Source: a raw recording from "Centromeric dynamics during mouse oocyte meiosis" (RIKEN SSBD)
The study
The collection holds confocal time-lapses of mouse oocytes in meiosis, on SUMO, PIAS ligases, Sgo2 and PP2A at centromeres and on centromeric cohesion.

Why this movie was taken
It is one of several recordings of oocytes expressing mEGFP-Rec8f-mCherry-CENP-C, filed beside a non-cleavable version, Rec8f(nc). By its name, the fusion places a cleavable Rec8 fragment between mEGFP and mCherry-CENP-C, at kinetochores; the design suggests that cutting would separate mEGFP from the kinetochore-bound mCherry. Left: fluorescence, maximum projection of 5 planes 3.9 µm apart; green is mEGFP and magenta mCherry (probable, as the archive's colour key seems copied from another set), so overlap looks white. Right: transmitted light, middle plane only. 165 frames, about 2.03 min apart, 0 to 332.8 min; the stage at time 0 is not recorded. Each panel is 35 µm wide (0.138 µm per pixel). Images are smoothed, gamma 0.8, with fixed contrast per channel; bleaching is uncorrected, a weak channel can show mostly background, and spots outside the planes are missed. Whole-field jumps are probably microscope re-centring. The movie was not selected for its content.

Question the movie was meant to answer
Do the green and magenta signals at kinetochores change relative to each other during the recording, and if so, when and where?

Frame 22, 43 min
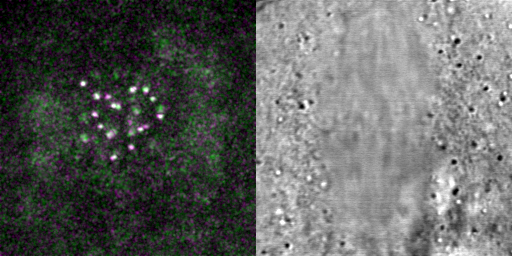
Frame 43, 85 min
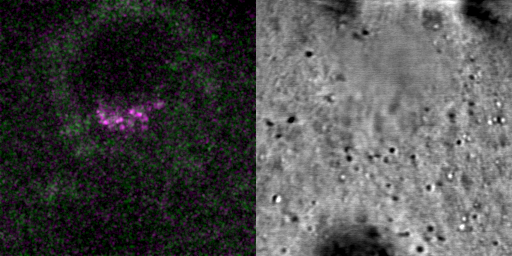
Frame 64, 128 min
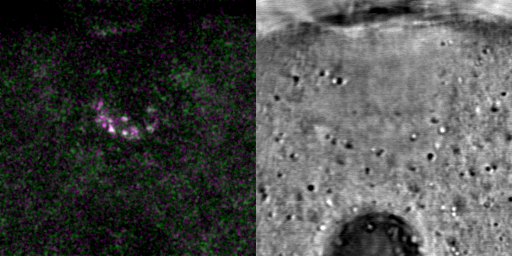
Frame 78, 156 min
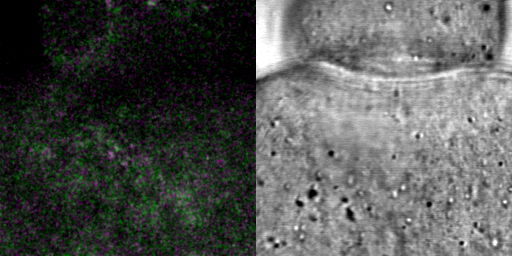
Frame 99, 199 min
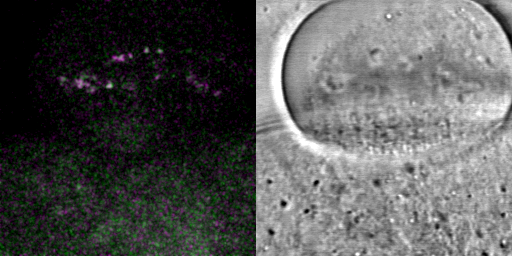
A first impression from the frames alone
Intact sensor returns to meiotic kinetochores within tens of minutes. Frames: mEGFP is lowest at 80-95 min, is rising by about 99 min and is present at most foci by 112-128 min, roughly doubling per kinetochore while mCherry ends near its 85 min level. Cleavage of a covalent linker cannot reverse, so uncut fusion must have loaded. Inference: CENP-C, often treated as a stable inner-kinetochore protein, exchanges or is newly added between meiosis I and II, so the sensor can re-arm for meiosis II. The rise also gives a latest time for separase being restrained again.

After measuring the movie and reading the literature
Cut kinetochore sensor regains green after anaphase I
In both mouse eggs filmed through the first division with a cuttable sensor, the green tag lost from kinetochores came back within about an hour while the red tag did not rise to match, which suggests, without proving it, that uncut sensor loads before the second division.

What cannot be tested here comes first. No bleaching-recovery, translation-block or native CENP-C experiment exists in these movies, and bleaching is uncorrected. The return of green is seen; its cause is inferred.

The fusion reports cutting by separase as loss of green from kinetochores that stay red. In the main oocyte, homologues part at 65-67 min and within about 20 min the green/red ratio falls to a third. From about 87-97 min green in the retained crescent doubles (28.8 to 60.3 units) while red drifts down (90 to 78), and the ratio goes from 0.31 to about 0.75. Cytoplasmic green/red is flat in the same frames. Polar-body kinetochores, magenta at 69-73 min, are near-white when next seen at about 158-160 min, one polar body, not followed between.

Green returns in 2 of 2 cleavable oocytes passing anaphase. In L2 the ratio falls to 0.42 after anaphase at about 20 min, rises from about 49 min and regains its starting level by about 95-110 min. It is absent in 2 of 2 non-cleavable oocytes passing anaphase and in 2 cleavable oocytes where no anaphase was seen. The behaviour follows cleavage.

Could processing produce it? Both channels share the five-plane maximum projection, smoothing and gamma, and the non-cleavable crescent keeps its ratio, so probably not. Plane gaps do lose spots, and fixed contrast clips bright pixels. L2 red is 9-14% saturated, so its flat red is unreliable; L8 green is unsaturated during recovery.

A cut bond does not re-form, so uncut fusion loading is the simplest cause. Only L8 supports replacement over addition, because its red does not climb alongside green; hidden bleaching, or slower red maturation in new fusion, could mimic that, and L8 recovers only partly. Rebinding of free green fragment is unlikely but not excluded. Whether the fusion comes from an old pool or new translation is unknown. The first reader's separase timing is weak: the rise marks when loading outpaces cutting, or when the Rec8 piece stops being a good substrate.

The nearest paper opened finds CENP-C mobile in interphase and much less so in mitosis in chicken cells; separase re-inhibition after meiosis I is also known. What is left as new is return of an intact CENP-C sensor between the two meiotic divisions, in two oocytes. The likely source paper was unavailable and its Figure S4A may show it.

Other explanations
1. Addition of uncut fusion on top of cut fusion, with red bleaching or loss hiding it. For: bleaching uncorrected; L2 red saturated; partial recovery in L8; in mut_L9 both colours rise into telophase and then halve (mask mean about 117 at frame 101 to 61-64 at frame 126), so binding or packing changes anyway. Against: near-full ratio recovery in L2 would need most old red to disappear. Likelihood 30%.
2. Freed mEGFP-Rec8 fragment rebinds kinetochores. For: colour cannot tell it from the fusion. Against: kinetochore green is lowest when free fragment should be most abundant; no known binding site. Likelihood 10%.
3. Focus, depth, gain, bleaching, projection or saturation artefact. For: L2 saturation, and L2 cytoplasmic ratio drifts 1.45 to 1.66. Against: 14% drift cannot give a 2.5-fold change; red saturation at the floor would make the true floor lower, not create a rise; green doubles unsaturated in L8 with flat cytoplasm. Likelihood 4%.
4. Crowding in the telophase crescent distorting background. Against: the mut_L9 crescent holds 1.0; green rises while the L8 crescent is compact. Likelihood 3%.
5. Uneven maturation of the two tags in new fusion. Would raise green before red and mimic replacement, but still needs uncut fusion to load. Not excluded.
6. Separase still active, but the Rec8 fragment becomes a poor substrate (for example dephosphorylated). Affects the timing claim; not excluded.

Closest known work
Nearest: PMC8942963 (opened, passages): FRAP in chicken DT40 cells; CENP-C is highly mobile in interphase and much less mobile in mitosis, and it cites a similar human result. Same: CENP-C exchange depends on cell-cycle state. Differs: mitotic cells, seconds to minutes, no meiosis, no cut sensor. Left as new: return of an intact CENP-C-based sensor in the meiosis I-II gap of 2 mouse oocytes.
PMC12436617 (opened, passages): separase sensor on chromosomes in mouse oocytes; separase re-inhibited after meiosis I by cyclin B1-Cdk1. Differs: chromosome-targeted Scc1 sensor; no passage read reports intact sensor returning.
PMC12017502 (opened, passages): H2B-anchored Scc1 and Rec8 sensors cut with the same timing. Differs: H2B anchor, 10-min frames, no return reported in passages read.
PMC13679647 (opened, passages): CENP-C levels in ageing mouse oocytes; no CENP-C turnover in passages returned.
PMC8629431 (opened, passages): CENP-C sequence used to target TEV protease; no turnover result.
PMC10721191 (abstract only): dynamic CENP-C in Drosophila oocyte prophase; other organism and stage.

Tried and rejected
Measurements against or limiting the reading: L8 recovers only to about 0.75; L2 red is 9-14% saturated at its floor and early recovery; the L2 mask shrinks from about 600 to 100-300 pixels, so its late mean comes from fewer spots (integrated green still rises 28,300 to 50,500 from frame 23 to 41, then falls); L2 cytoplasmic ratio drifts up 14%; by red-selected spots L2 dips again to 0.43-0.59 at frames 76-88 when the image is dim, taken as noise selection but not re-measured with the mask; non-cleavable spot ratios drift up slowly (mut_L9 about 1.0 to 1.17, mut_L7 about 0.9 to 1.1-1.3).
A first batch plot gave no output and was redone. Red-only selection biases the ratio down and green-only up when dim; replaced by mask and green+red selection. The L2 fit to integrated green failed (negative lower bound) and is not used. Integrated red rises from anaphase to telophase in L8 and mut_L9; compaction into few planes could cause it, so no loading claim is drawn. A search on CENP-C Cdk1 phosphorylation was refused, quota spent.

